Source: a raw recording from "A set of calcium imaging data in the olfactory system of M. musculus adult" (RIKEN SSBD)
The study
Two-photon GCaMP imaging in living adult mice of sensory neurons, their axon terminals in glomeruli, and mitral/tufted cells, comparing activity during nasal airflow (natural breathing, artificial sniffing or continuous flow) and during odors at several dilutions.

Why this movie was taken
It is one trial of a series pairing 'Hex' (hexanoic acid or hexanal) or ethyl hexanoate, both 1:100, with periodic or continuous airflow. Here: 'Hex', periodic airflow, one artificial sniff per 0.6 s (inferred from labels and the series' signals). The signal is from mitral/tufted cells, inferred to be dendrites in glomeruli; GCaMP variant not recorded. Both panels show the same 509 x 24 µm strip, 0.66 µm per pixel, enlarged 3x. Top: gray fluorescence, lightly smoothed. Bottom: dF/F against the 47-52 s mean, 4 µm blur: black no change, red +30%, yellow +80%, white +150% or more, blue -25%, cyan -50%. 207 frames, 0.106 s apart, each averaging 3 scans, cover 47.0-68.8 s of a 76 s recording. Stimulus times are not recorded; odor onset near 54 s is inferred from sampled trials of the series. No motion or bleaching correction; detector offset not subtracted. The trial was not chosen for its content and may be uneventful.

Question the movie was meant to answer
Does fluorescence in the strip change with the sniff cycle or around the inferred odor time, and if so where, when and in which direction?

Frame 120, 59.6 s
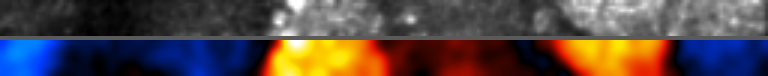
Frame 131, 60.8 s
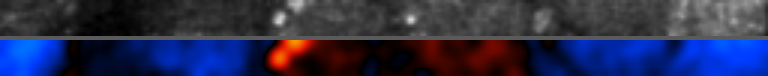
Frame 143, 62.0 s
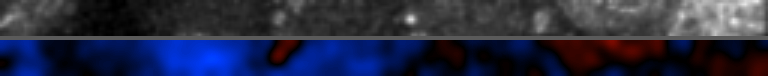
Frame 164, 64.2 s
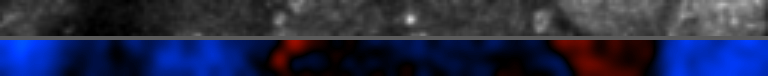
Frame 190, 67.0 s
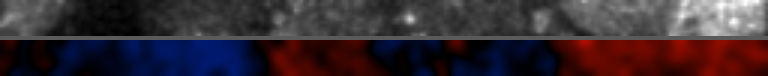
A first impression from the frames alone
After the last odor surge, one glomerulus undershoots for about a second, then rebounds for several seconds. Frames: the patch is about 15-23% low from 60.8 to 61.9 s, crosses its mean at 62.0 s, and is clearly raised at 62.6-66.9 s, with peaks of 20-25%. Its sniff swing rides on the raised level, which drains by the end. The similarly driven first responder undershoots but shows no comparable rebound. Inference: post-inhibitory rebound, delayed release of airflow drive, or a genuine odor-offset response specific to this glomerulus. Landmarks stay stable, and the notes report recurrence in a second trial of the same odor.

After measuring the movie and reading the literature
One glomerulus dips, then rebounds, after odor
When a pulsed 'Hex' odor stops, one patch in a mouse's smell center drops below its resting level for about half to one and a half seconds and then stays brighter than before for several seconds, in three of three trials with this odor and none of three with another.

Tests that would decide the cause (sensory-terminal imaging, odor sensor, blank air, varied odor duration) cannot be run on this material. What follows is firm on the signal and open on the mechanism.

After the last 'Hex' pulse, one glomerular patch falls from +107% at 60.2 s to about -40%, recrosses baseline at 62.0 s and then sits 20-30% above its pre-odor level for several seconds. Pre-odor cycle means never left -7 to +4%. Every pixel of the patch darkens and later brightens, and the rise shares the odor response's internal pattern (r = 0.83). Landmarks hold still. Averaging three scans cannot make it, and there is no projection; the excerpt ends before full return. Percentages depend on the black level, signs do not.

Dip and multi-second rise occur in 3 of 3 Hex trials; the rise occurs in 0 of 3 ethyl hexanoate trials, which show only a brief post-offset bump. All trials appear to be one strip in one animal.

In the two periodic Hex trials the patch stops following the imposed airflow during the dip (4.2 and 3.6, below all pre-odor windows), while its neighbor continues. That is loss of response, whether at the sensory neuron or in the bulb.

In the single continuous-flow Hex trial the dip is shorter and shallower (0.63 s, -30%, against 1.4-1.5 s, -45%) and the rise larger (+36% against +20%). A rebound scaled by inhibition predicts the reverse, so I lean slightly to lingering Hex drive unmasked as inhibition fades. Evidence against: an odor-suppressed patch recovers later after Hex only in periodic flow, not in continuous flow; the first responder shows no lingering excitation; and residual odor should peak during the dip. Circuit release from inhibition is almost equally likely.

The first reader's wording needs two changes: the first responder does overshoot, later, less, and for both odors, and 9-20% remains at the end.

The record says nothing on offset and the source paper was not available. The nearest result I opened is PMC13066794: odor-specific OFF responses in mouse M/T glomeruli, attributed to release of inhibition, in groups nearly exclusive of ON responders. Slow post-offset glutamate (PMC8059884) and juxtaglomerular rebound (PMC3578271) are also in print. What remains is a well-repeated new case: one glomerulus strongly ON, then unresponsive to airflow, then raised.

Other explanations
1. Circuit release from inhibition or post-inhibitory rebound; about 38%. For: odor-specific, follows a dip; the sniff response is lost in the dip (2/2 periodic Hex); OFF excitation of M/T glomeruli and rebound firing in juxtaglomerular cells are published. Against: largest rebound follows the shallowest dip; x 160-240 goes to about -50% and never rises above baseline in the Hex trials.
2. Sensory-neuron offset effect (receptor release or adaptation and recovery); about 13%. For: would also explain loss of the airflow response. Against: the patch is driven upward by each pulse; untestable here.
3. Valve or pressure transient, or airflow drive alone; about 3%. For: the patch shows a short bump after ethyl hexanoate offset (up to +37, +34 and +22%; in the periodic trial not separable from the sniff swing). Against: no multi-second rise in 0/3; sniff amplitude after the gap is not increased (15-21 against 18-21). Blank-air trials not available.
4. Motion, focus, bleaching, display; about 2%. Against: checks.
5. Brain state or spontaneous activity; about 2%. Against: time-locked, 3/3 against 0/3.

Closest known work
Nearest: PMC13066794 (opened, passages). Same: mouse M/T glomerular dendrites, 5-s odors, odor-specific OFF responses, rebound of glomeruli suppressed during odor, odor information persisting for many seconds; release of inhibition proposed. Differs: ON and OFF ensembles called nearly mutually exclusive, whereas here one glomerulus is driven by every pulse, dips and is then raised; awake mice; no imposed periodic/continuous airflow.
PMC8059884 (opened, passages): glutamate onto M/T dendrites with slow return after offset, facilitating rises (example hexanoic acid) and 3.5% biphasic pairs. Differs: glutamate; no dip-then-rebound in the passages read.
PMC3578271 (opened, passages): OFF and rebound responses in juxtaglomerular cells, not M/T dendrites.
PMC3610170 (opened, passages): apparent offset responses from sniff bursts; here airflow is imposed.
PMC4219419 (opened) and PMC5719977 (opened): nothing relevant matched. PMC6397952 (concentration-decrement responses): abstract only.
Left as new: the ON-dip-raised sequence in one glomerulus, with loss of the airflow response in the dip.

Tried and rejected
- Motion/defocus: at most 0.4 px at landmarks in the main movie. The far-right window correlates poorly in continuous trials because brightness changes there; not used. The first registration script failed and was rerun; one pixel-count block failed in a check and was rerun in a check.
- Projection, averaging, excerpting: the strip is one plane, no projection. Averaging 3 scans (0.106 s) and smoothing cannot create a dip of 0.6-1.5 s or a rise of 5 s. The 47-68.8 s excerpt hides the return to baseline, so the full duration is unknown; out-of-focus neuropil cannot be excluded.
- Black level: changes size, not sign. Ratio scaling and gamma: same result in raw display gray.
- Increased sniff gain: rejected.
- Neighbor spread: adjacent bright patch stays near 0 at 62.6-66 s.
- Two small bright spots at x 277 and 295 stay raised after Hex without dipping below baseline; they look like slow decay.
- Residual-odor clue from x 0-45: weak, fails in continuous flow.
- In Hex_6 the 60.9-61.8 s window is already mixed (+12 gray) because its dip ends at 61.28 s; the dip there rests on 0.63 s. It also shows no loss of sniff modulation to test.
- Positive check: the same measurement detects odor responses and the first responder's late overshoot.

